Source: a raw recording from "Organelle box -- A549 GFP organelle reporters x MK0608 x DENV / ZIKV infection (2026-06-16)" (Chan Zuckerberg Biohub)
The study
Live A549 human lung adenocarcinoma cells carry one GFP organelle marker and one mCherry virus reporter. Wells are uninfected or infected with the matching virus (dengue or Zika), with the antiviral MK-0608 (blocks viral genome replication) or its solvent DMSO. Imaging is by spinning-disk confocal.

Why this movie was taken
It is one field of well A3, uninfected with DMSO, the control without virus or drug, in a collection comparing infection and drug arms. Nobody chose it for what it shows. Top left: GFP-G3BP1, a stress-granule marker (maximum projection, perhaps not the cells' whole depth). Top right: label-free phase, one plane. Bottom left: mCherry pAL40, a dengue infection sensor; from general knowledge, such sensors are anchored in the endoplasmic reticulum and move into the nucleus once the viral protease cuts them. Bottom right: merge, GFP green, mCherry magenta. Four frames, at 0, 6, 12 and 18 h after the first; 0.353 µm per pixel. Cells can move, divide or detach unseen between frames. Fluorescence is reduced in size, with gamma 0.7 and fixed contrast; the brightest parts can saturate. Bleaching, drift and focus are uncorrected.

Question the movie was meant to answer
Without virus or drug, how are G3BP1 and the sensor distributed in the cells, and does either, or the cells themselves, change over 18 h?

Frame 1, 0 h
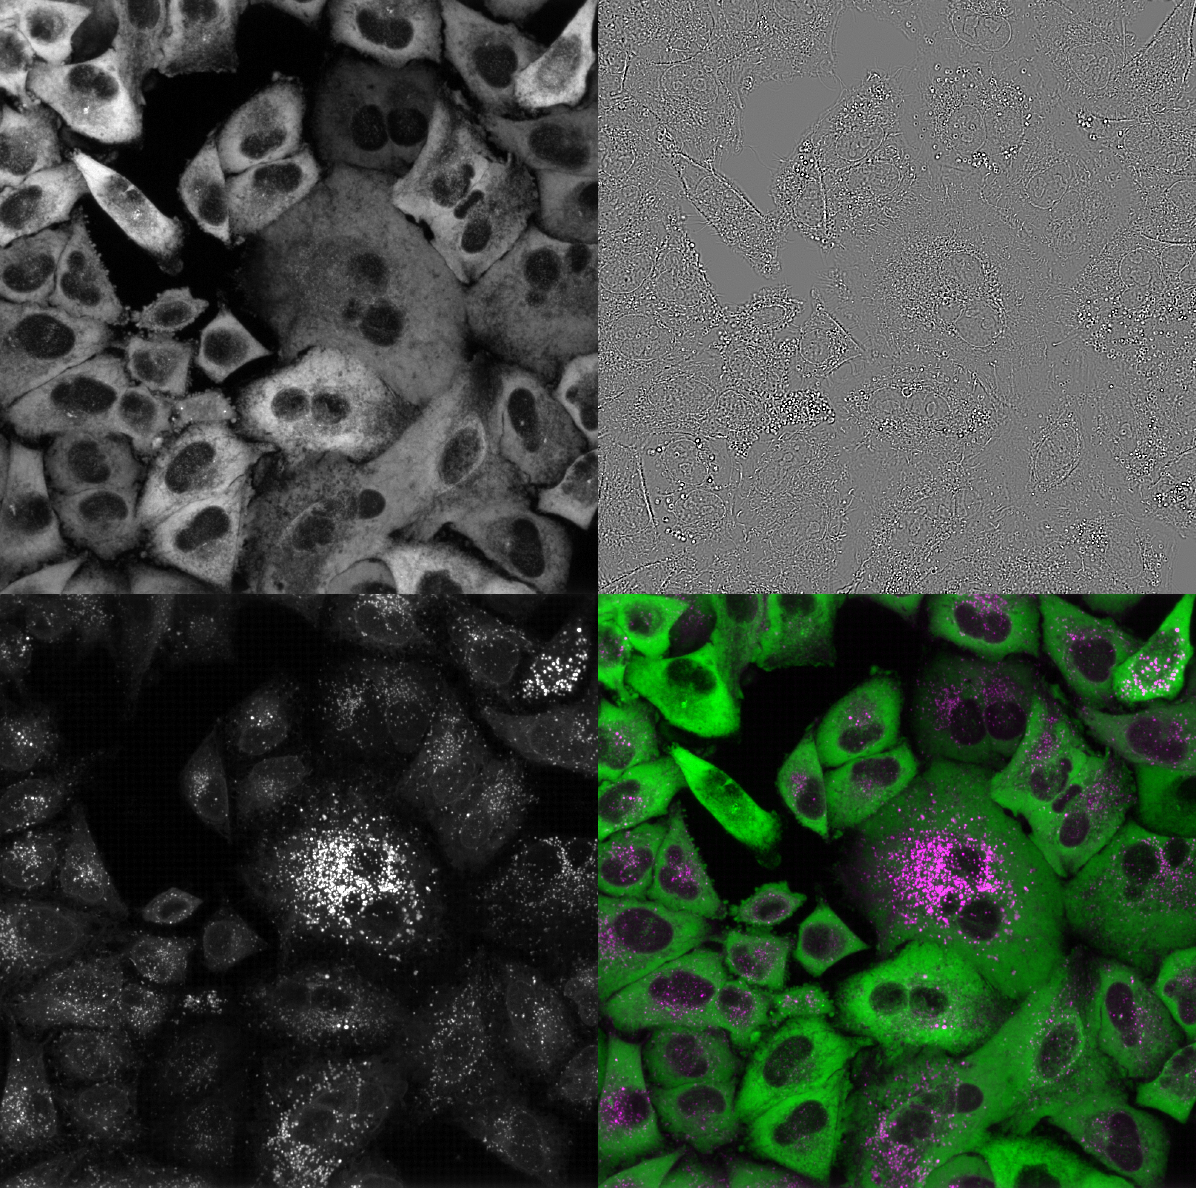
These A549 cells are at rest as far as stress granules are concerned. G3BP1 is an RNA-binding protein that normally stays dispersed in the cytosol. When stress stalls translation and releases mRNA from ribosomes, it condenses with that RNA into granules. Here GFP-G3BP1 fills the cytoplasm smoothly and is largely excluded from nuclei. The exceptions are a few bright spots in a narrow, strongly expressing cell beside the gap and in a small cell fragment, and lone specks near the nuclei of scattered cells. They could be small granules or clumps from overexpression, which alone can drive granule assembly [PMC13036192]. Brightness differs widely between neighbours, probably reflecting unequal transgene expression and cell thickness.

The sensor should sit on ER membranes until a dengue protease frees its mCherry to enter the nucleus, as in a similar reporter [PMC9640912]. Many nuclei are outlined by a thin sensor rim around a dimmer interior, as expected if uncut sensor lies in the ER and the nuclear envelope continuous with it. Far brighter perinuclear puncta lie over this faint haze. My guess is lysosomes or autophagic bodies, where mCherry resists proteases and can accumulate after being cut from its partner [PMC10085801], though aggregates are possible.

The puncta are especially large and dense in a huge, thinly spread cell with three nuclei, one of them small. Several other cells hold two nuclei, consistent with failed cytokinesis or fusion. Open gaps take up about a tenth of the field, so cells have room to spread or divide.

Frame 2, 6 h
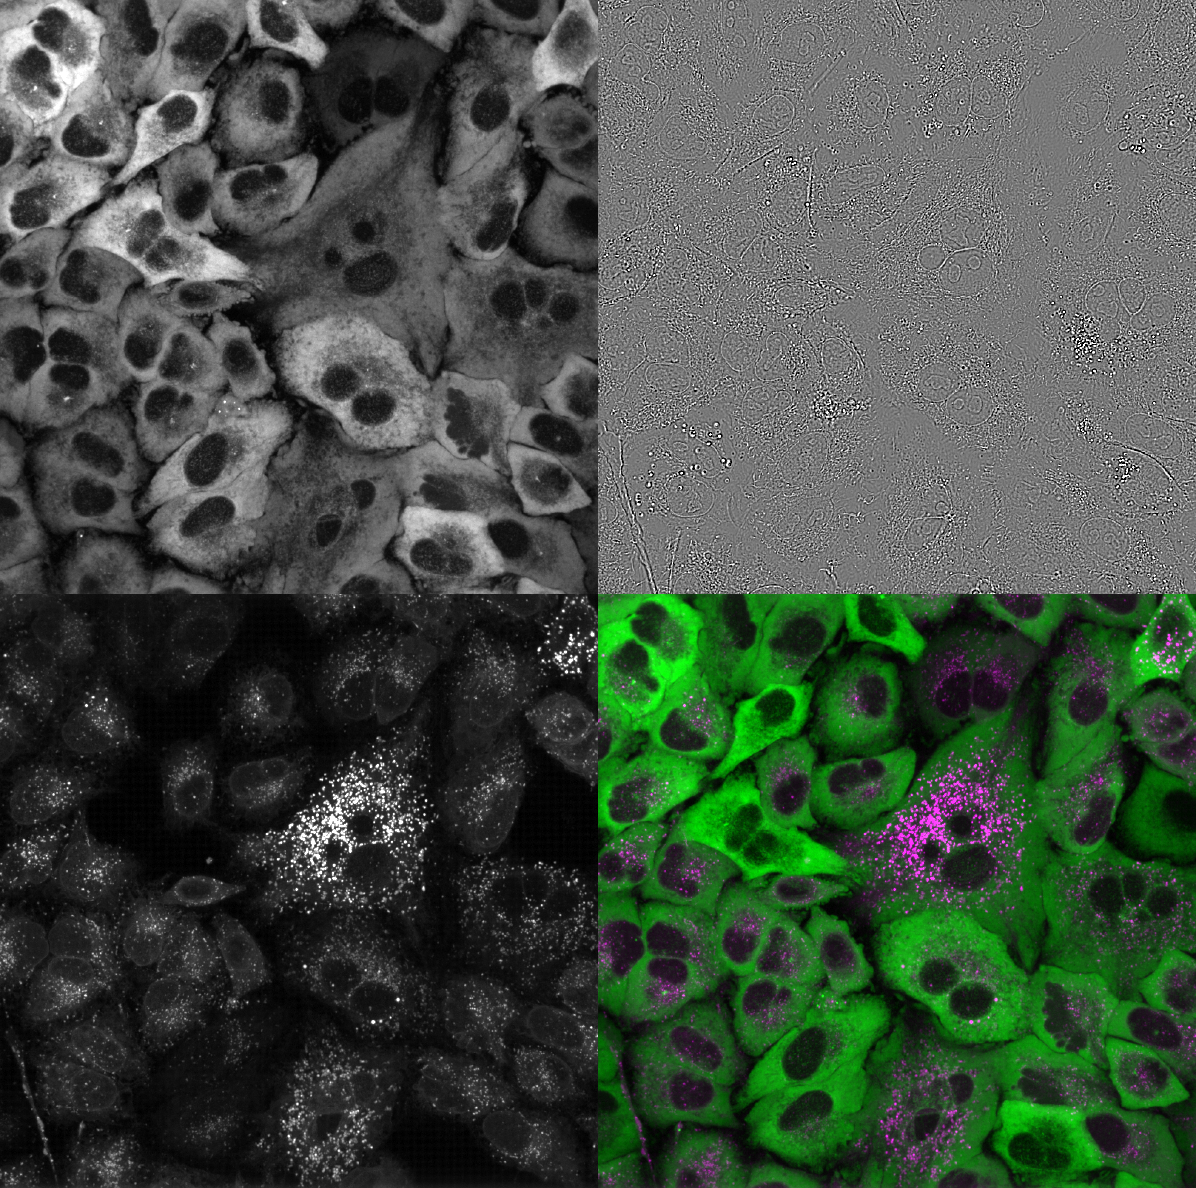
The monolayer has closed most of its gaps while staying unstressed: uncovered ground falls from about 11% to 4% of the field. Cells have moved and spread into the open space of 0 h, and G3BP1 remains smooth in the cytosol. That crowding has left no visible stress-granule response. The few bright spots still sit in scattered cells and in a small cell fragment.

The giant cell has gone from a broad disc to an angular shape with drawn-out corners, probably pulled or squeezed by its neighbours as they pack in. Its cloud of sensor puncta has lengthened from about 43 to 54 µm but is still dense, so the puncta are a lasting feature of this cell. All three of its nuclei remain.

Where one elongated cell lay below it, two adjacent cells now have ragged, lobed nuclei. They may be recent daughters re-forming nuclei, though the division was not seen.

No nucleus has filled with sensor, and the rims around nuclei persist, which argues against background cleavage. Some G3BP1-bright cells in the former gap carry almost no sensor, so expression is uneven.

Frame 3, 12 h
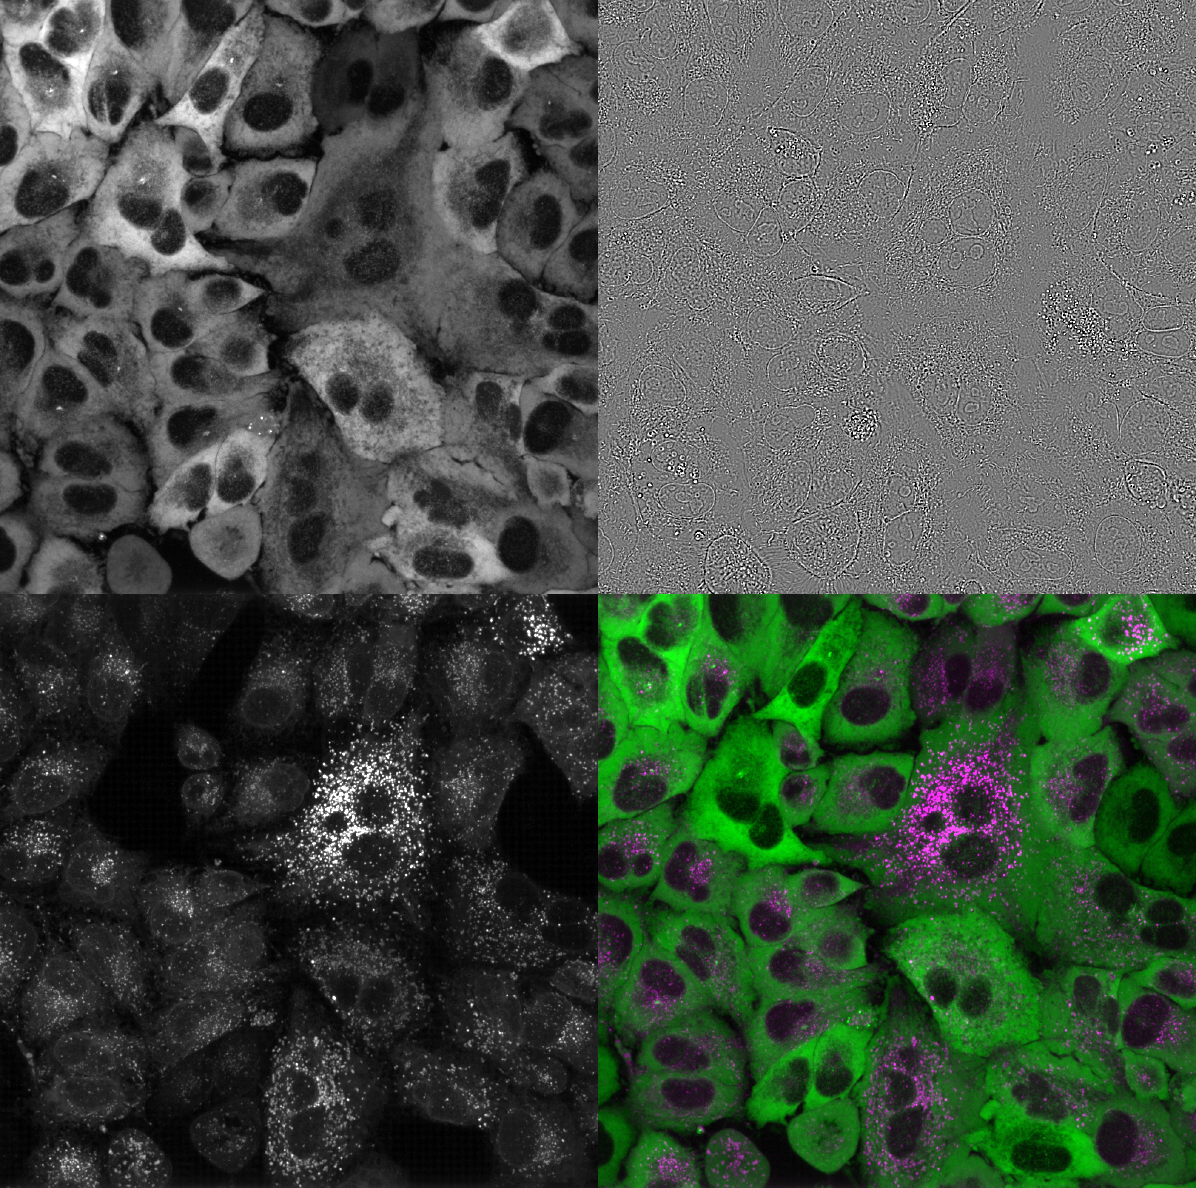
The layer is still proliferating while G3BP1 and the sensor keep their baseline distribution. Near the lower edge, two cells have rounded up and show no clear dark nucleus in the G3BP1 signal; one has only a mottled central patch, perhaps condensed chromosomes. This fits mitosis, when the nuclear envelope breaks down and cytosolic protein is no longer kept out. Ground between them that was covered at 6 h is now bare and crossed by fine strands in phase, probably retraction fibres, so their rounding probably opened this gap. Left of the giant cell, one sensor-expressing cell has been replaced by two small, adjacent ones, probably its daughters, though cytokinesis fell between frames.

One of the ragged nuclei seen at 6 h seems to have given way to smoother ovals, consistent with nuclei re-forming, but a neighbouring cell still holds a lobed cluster, which suggests faulty chromosome segregation.

The giant cell persists with three nuclei and abundant puncta, showing no sign of dying. Even the rounded cells keep G3BP1 diffuse, and no interphase nucleus has filled with sensor, so neither crowding nor apparent division has visibly triggered either reporter.

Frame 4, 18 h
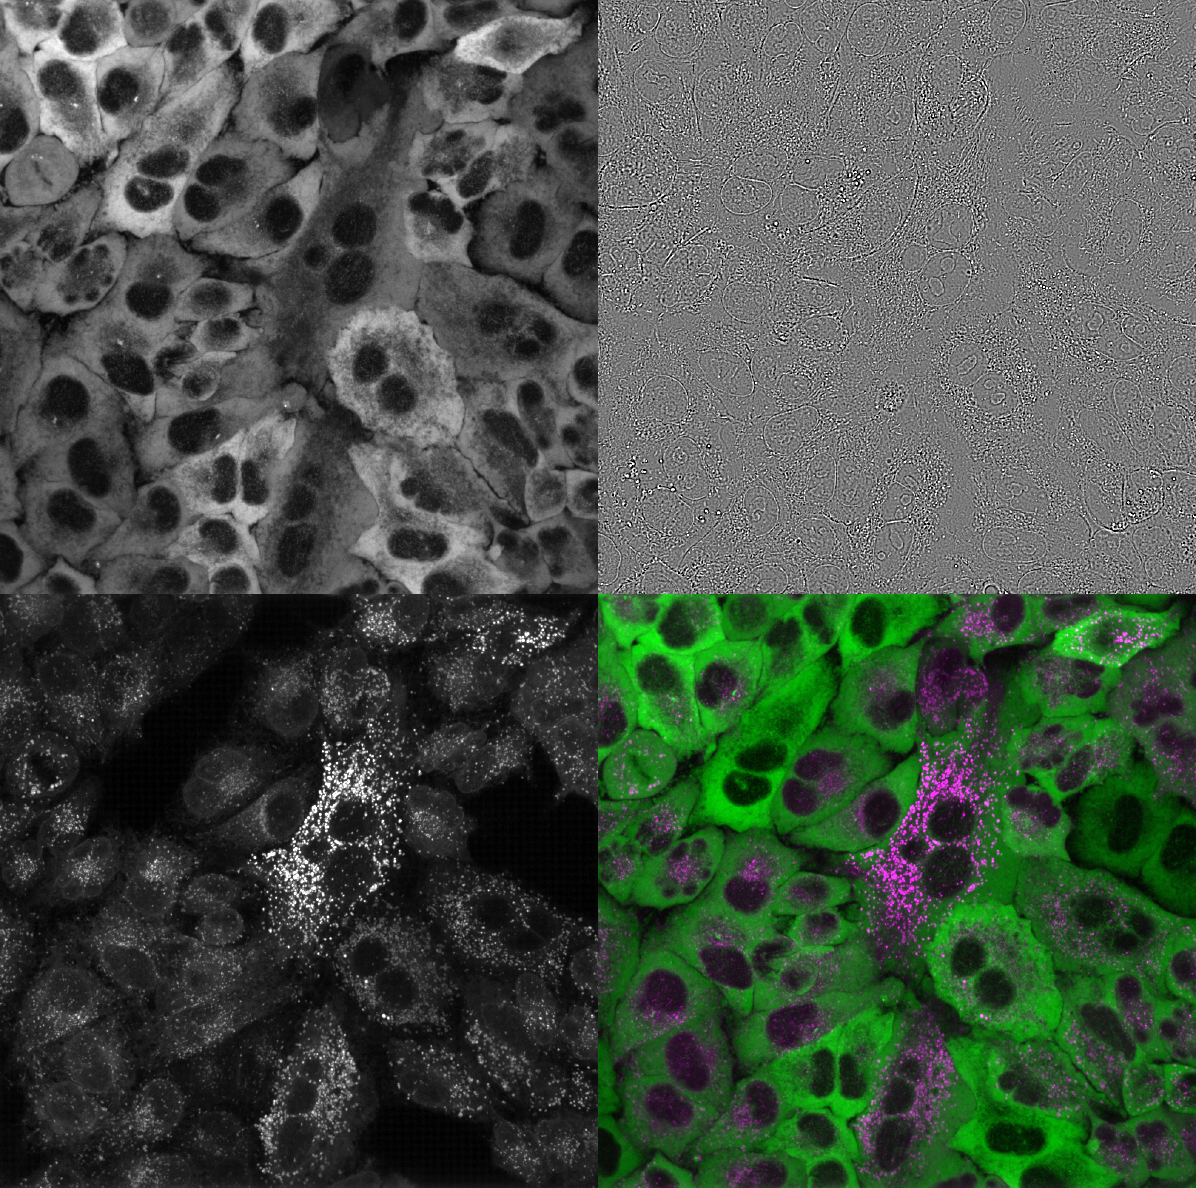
The layer is still dividing, and G3BP1 and the sensor keep their resting distribution. One rounded cell at the left edge has a thin bar, about 11 µm long, that is dark in G3BP1, most likely a metaphase plate seen edge-on. Sensor puncta are cleared from a wider zone around it, as expected if the spindle keeps membranes and organelles out. The two rounded cells of 12 h are gone, and spread cells with formed nuclei fill their gap, consistent with completed divisions.

Some divisions appear faulty. Where two small, apparent daughters lay at 12 h, one outline now holds two nuclei. If these are the same nuclei, cytokinesis probably regressed; that would help explain the many binucleate cells. Left of the giant cell, nuclei that had a few lobes at 12 h are now clusters of small lobes, each rimmed by sensor, suggesting that envelope formed around scattered chromosomes. To its right, three ragged or lobed nuclei replace one notched nucleus, perhaps after an abnormal division.

The giant cell's puncta now form a longer, narrower band, about 78 by 31 µm, beside its three nuclei, probably as neighbours crowd in. The mitotic cell's G3BP1 is diffuse except for a few bright specks near one end of the plate, too few to read as a stress response. No interphase nucleus has filled with sensor. In these four snapshots, the cells change but neither reporter clearly relocates; transient granules could be missed.

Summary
G3BP1 normally stays dispersed in the cytosol and condenses with untranslated mRNA when stress stalls translation. The sensor should stay outside nuclei unless a viral protease cuts it. In these uninfected A549 cells, both reporters kept their resting distribution in all four snapshots, while the layer kept changing. At 0 h G3BP1 was smooth, apart from a few bright spots in scattered cells and a fragment; the sensor outlined nuclei faintly and was brightest in perinuclear puncta. By 6 h cells had moved and spread into the gaps, and uncovered ground fell from about 11% to 4%. At 12 h two rounded cells without clear nuclei suggested mitosis, and a gap had opened beside them. By 18 h spread cells filled that gap, and another rounded cell carried a probable metaphase plate. Binucleate cells and lobed nuclei suggest that some divisions fail. A giant, puncta-rich cell with three nuclei survived throughout, changing from a broad disc to a narrower, angular form, probably as neighbours packed around it.

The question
The movie largely answers this. G3BP1 is mostly diffuse and cytoplasmic at every time, and the sensor is a faint haze with nuclear rims plus bright puncta. Neither relocates by 18 h. The comparison with two fields of the dengue well is strong: there, most nuclei had filled with sensor by 12 h, the rims had gone, and G3BP1 spots were plentiful in some cells by 18 h. Here nuclear sensor stayed flat and spots did not build up. Above the giant cell, two G3BP1-dim cells pack together by 18 h; the one clear nucleus stays dimmer in sensor than its cytoplasm, so this is not translocation. Sensor level did drift: the median over cell-covered area rose about 45%, while G3BP1 rose only about 5%. Two other fields of this well rose about 5 and 30%, so crowding or slow accumulation could explain it. The cells close gaps (0 to 6 h) and apparently divide (6 to 18 h). Six-hour gaps could hide brief granules.

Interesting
1. Many cells hold two or more nuclei or lobed clusters, notably at 6 and 18 h. This could mean failed cytokinesis and chromosome missegregation, or fusion. The shapes are clear, the cause uncertain. Imaging labelled DNA every few minutes, with parental cells and a low-light control, would separate division failure, fusion, reporter effects and light damage.

2. The sensor appears in two pools: a faint haze with nuclear rims, probably ER, and bright puncta, most striking in the giant cell. In the dengue fields the haze and rims disappear as nuclei fill, but puncta remain, as if the viral protease cannot reach or release that pool. mCherry resists lysosomal proteases [PMC10085801], so puncta could partly reflect ER turnover and cell age. The pattern is certain, the identity a guess. Lysosome and ER dyes, with a lysosomal protease inhibitor, would test this.

3. Some cells carry almost no sensor, whether G3BP1 is bright, as in the former gap, or ordinary, as near the right edge. There, one such cell at 6 h is followed by two neighbours at 12 and 18 h, perhaps daughters inheriting silencing or transgene loss. I am confident of the unevenness, not the lineage. Such cells could hide infection; tracking, sorting and viral antigen staining would show this.

